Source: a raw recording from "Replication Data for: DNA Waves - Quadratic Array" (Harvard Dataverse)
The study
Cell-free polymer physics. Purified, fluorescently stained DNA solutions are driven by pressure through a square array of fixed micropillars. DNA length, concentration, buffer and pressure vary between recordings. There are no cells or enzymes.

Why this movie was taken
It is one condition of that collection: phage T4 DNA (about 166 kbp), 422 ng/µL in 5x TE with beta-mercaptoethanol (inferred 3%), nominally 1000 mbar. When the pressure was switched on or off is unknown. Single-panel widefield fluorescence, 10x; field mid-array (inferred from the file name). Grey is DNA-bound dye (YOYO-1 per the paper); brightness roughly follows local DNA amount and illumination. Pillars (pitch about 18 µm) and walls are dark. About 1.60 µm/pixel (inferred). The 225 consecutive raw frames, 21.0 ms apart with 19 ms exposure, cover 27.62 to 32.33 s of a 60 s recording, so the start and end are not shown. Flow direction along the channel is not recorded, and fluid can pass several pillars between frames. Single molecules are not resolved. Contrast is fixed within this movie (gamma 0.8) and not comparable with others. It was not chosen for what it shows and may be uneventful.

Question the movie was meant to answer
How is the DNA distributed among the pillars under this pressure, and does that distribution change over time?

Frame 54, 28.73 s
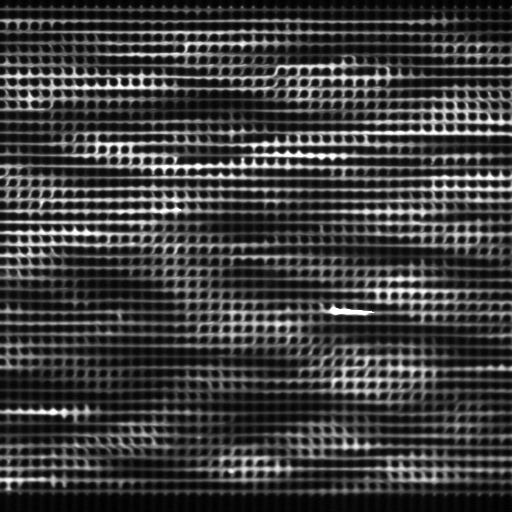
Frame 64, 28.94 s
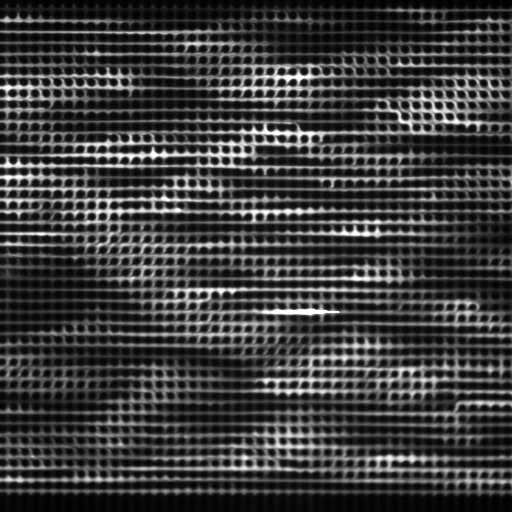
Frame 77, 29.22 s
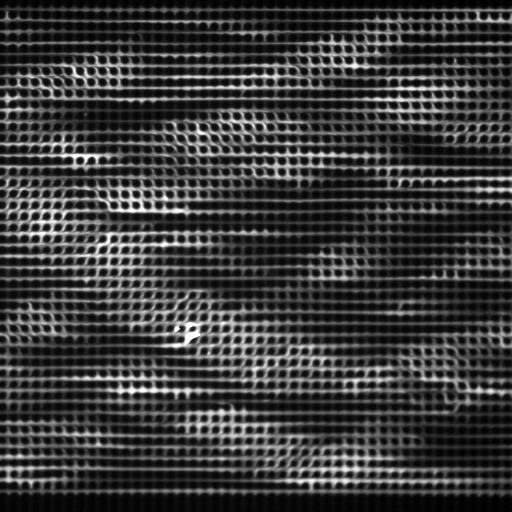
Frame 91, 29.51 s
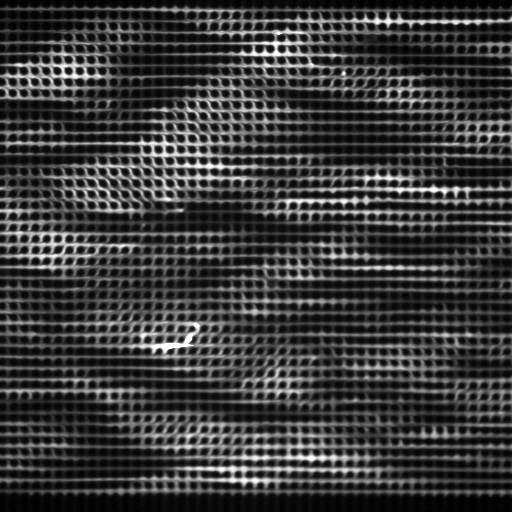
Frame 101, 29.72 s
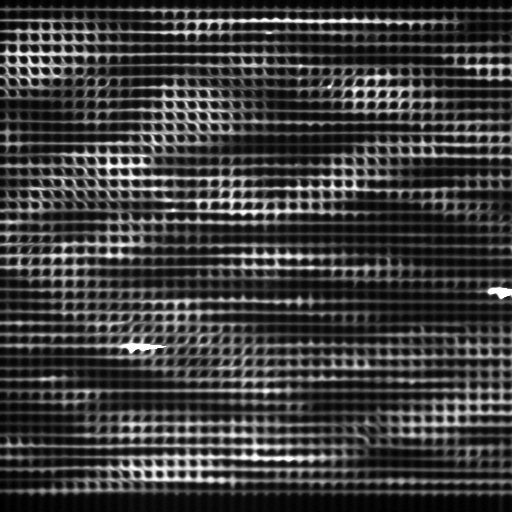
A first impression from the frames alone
Bridges always seem to lean toward the normal of their oblique band, as if DNA-rich bands refract the flow. Seen: in the clear oblique bands I can read, bridge lean and band orientation are opposite. Bands slanting one way carry bridges leaning the other way, in both mirror versions and at several times. The notes record this once (29.51 s) but not as a rule. Established knowledge: when flow crosses an oblique low-mobility layer in a porous medium, streamlines refract toward the layer normal. Inference: dense, viscous DNA bands may tilt the flow passively through mobility contrast, so lean need not itself be the signature of an elastic instability. Feedback could follow, because tilted flow reshapes the band. The source paper may already describe the band geometry.

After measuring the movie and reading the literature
DNA threads lean across slanted DNA-rich bands
When a dense DNA solution is pushed through a forest of tiny pillars, the DNA threads inside slanted DNA-rich bands lean the opposite way to the band (209 of 211 bands in three movies), and the lean fades when the flow slows although bands remain; the cause is not settled.

What is not tested comes first: flow velocity, viscosity and elastic stress were not measured, no weakly elastic control was available, and the source article could not be opened. The rule below is seen; its cause is inferred.

DNA solution driven through a square pillar array gathers into slanted DNA-rich bands. DNA threads bridging the gaps between pillars lean. The first reader proposed that lean and slant are always opposite, as if viscous bands refract the flow.

The rule is real in DNA-rich bands: 47 of 48 in this movie, 62 of 63 and 100 of 100 in two pressure-switch recordings of the same solution. By cell it is 97% of 50,326, against 28-40% for time-shifted pairings. A synthetic movie with bands but no lean gives almost none, of opposite sign. It does not extend to DNA-poor troughs, where lean is random (29 of 62 regions).

Does lean show flow direction? Only partly shown. Of eleven drifting aggregates six agree overall; the five with clear sideways motion and clear surrounding lean all agree.

If it does, incompressibility makes the sign natural: a band that slows the fluid must turn the flow toward its normal, whatever the cause of slowing. Is the cause simply DNA content? Two results speak against that alone. Lean rises only from 0.12 to 0.16 while density excess rises fivefold. And in three of three pressure decays lean falls much more than the contrast of the regions measured, for example 0.173 to 0.026 at contrast 0.29 to 0.21, also with similar thread sharpness. Passive refraction should not depend on speed. The main caveat is that gaps refill with DNA at low flow, so threads may stop tracing the flow; shears inserted into those images are recovered, but that tests only the measurement.

Other results favour, or do not exclude, passive refraction. Contrast rises 27-80 ms before lean at four of four onsets, about one time bin or less. A linear model correlates with lean at 0.60. The predicted reversal in troughs is absent overall, but appears in six of seven of the deepest regions, with faint threads; I call this test inconclusive. An earlier trough value in the band's sense was a smoothing error.

I favour a resistance partly generated by the flow, at about 55%, with passive refraction at 25%. Nearest opened papers: PMC10603618 describes mirrored waves and suggests feedback through higher local viscosity; PMC10893274 describes left/right switching at pillars. What remains new, subject to the unread source, is the counted sign rule and its fade with flow. Velocity tracking in bands and wedges would decide.

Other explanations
1. Purely passive viscous refraction set by DNA amount (first reader's idea), about 25%. For: correct sign; synchronous with density; linear Darcy prediction from total density r=0.60 against -0.05 to -0.14 in most shifted nulls (up to -0.14); contrast leads lean by 27-80 ms at 4 of 4 onsets, near the 63-84 ms bin; at the centre of the deepest troughs 6 of 7 regions reverse, as predicted, though faintly (45% of cells). Against: fade with flow at similar contrast; weak contrast dependence; no reversal over all troughs (prediction -0.032, found 0.000) or over cells where the model predicts one (52% reversed of 26,781). The trough tests are inconclusive because threads there are faint.
2. Vortex-pair symmetry breaking sets lean and lean then builds the band, about 15%. For: group reports left/right switching at pillars. Against: lean is not earlier at any of 4 onsets nor in averaged events. Simultaneous growth within a bin is not excluded.
3. Analysis or selection artefact, under 3%.
4. Camera or lattice tilt, under 2%: static lean is -0.002 and both signs occur in single frames.

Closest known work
Nearest: PMC10603618 (opened): mirrored wave orientations for round pillars; suggests feedback with waves influencing the flow by their higher local viscosity. Same: mirrored waves and the feedback idea in words. Left as new in passages read: the counted lean-slant rule and its fade with flow.
PMC10893274 (opened): DNA orientation switches left/right at pillars in quadratic and hexagonal arrays; two vortices per gap accumulate and shed DNA. Same: orientation switching linked to waves. Differs: no rule linking switch sign to band slant in passages read.
PMC7722355 (not opened, abstract opening): viscosity variations in layered porous media; no oblique DNA bands.
PMC6368571 (not opened, abstract opening): elastic waves between two obstacles; no concentration bands.

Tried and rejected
Tangent law: not testable, few steep bands. Lane-only density: 69%. Lean before contrast: not seen. Spatial offset between lean and band: best at zero. Trough test with smoothed lean: contaminated by neighbours, replaced by the unsmoothed test, which is null. Loss of metric sensitivity at low flow: rejected for the measurement, not for DNA as a flow tracer. Projection, averaging, excerpting: the main movie is consecutive raw frames (19 ms exposure), so averaging cannot create its lean; the other movies are time-binned, which blurs lean at high flow and so works against the observed fade. Widefield imaging sums over depth and cannot show flow normal to the chip. The main excerpt has no onset or end, so timing rests on the binned movies.

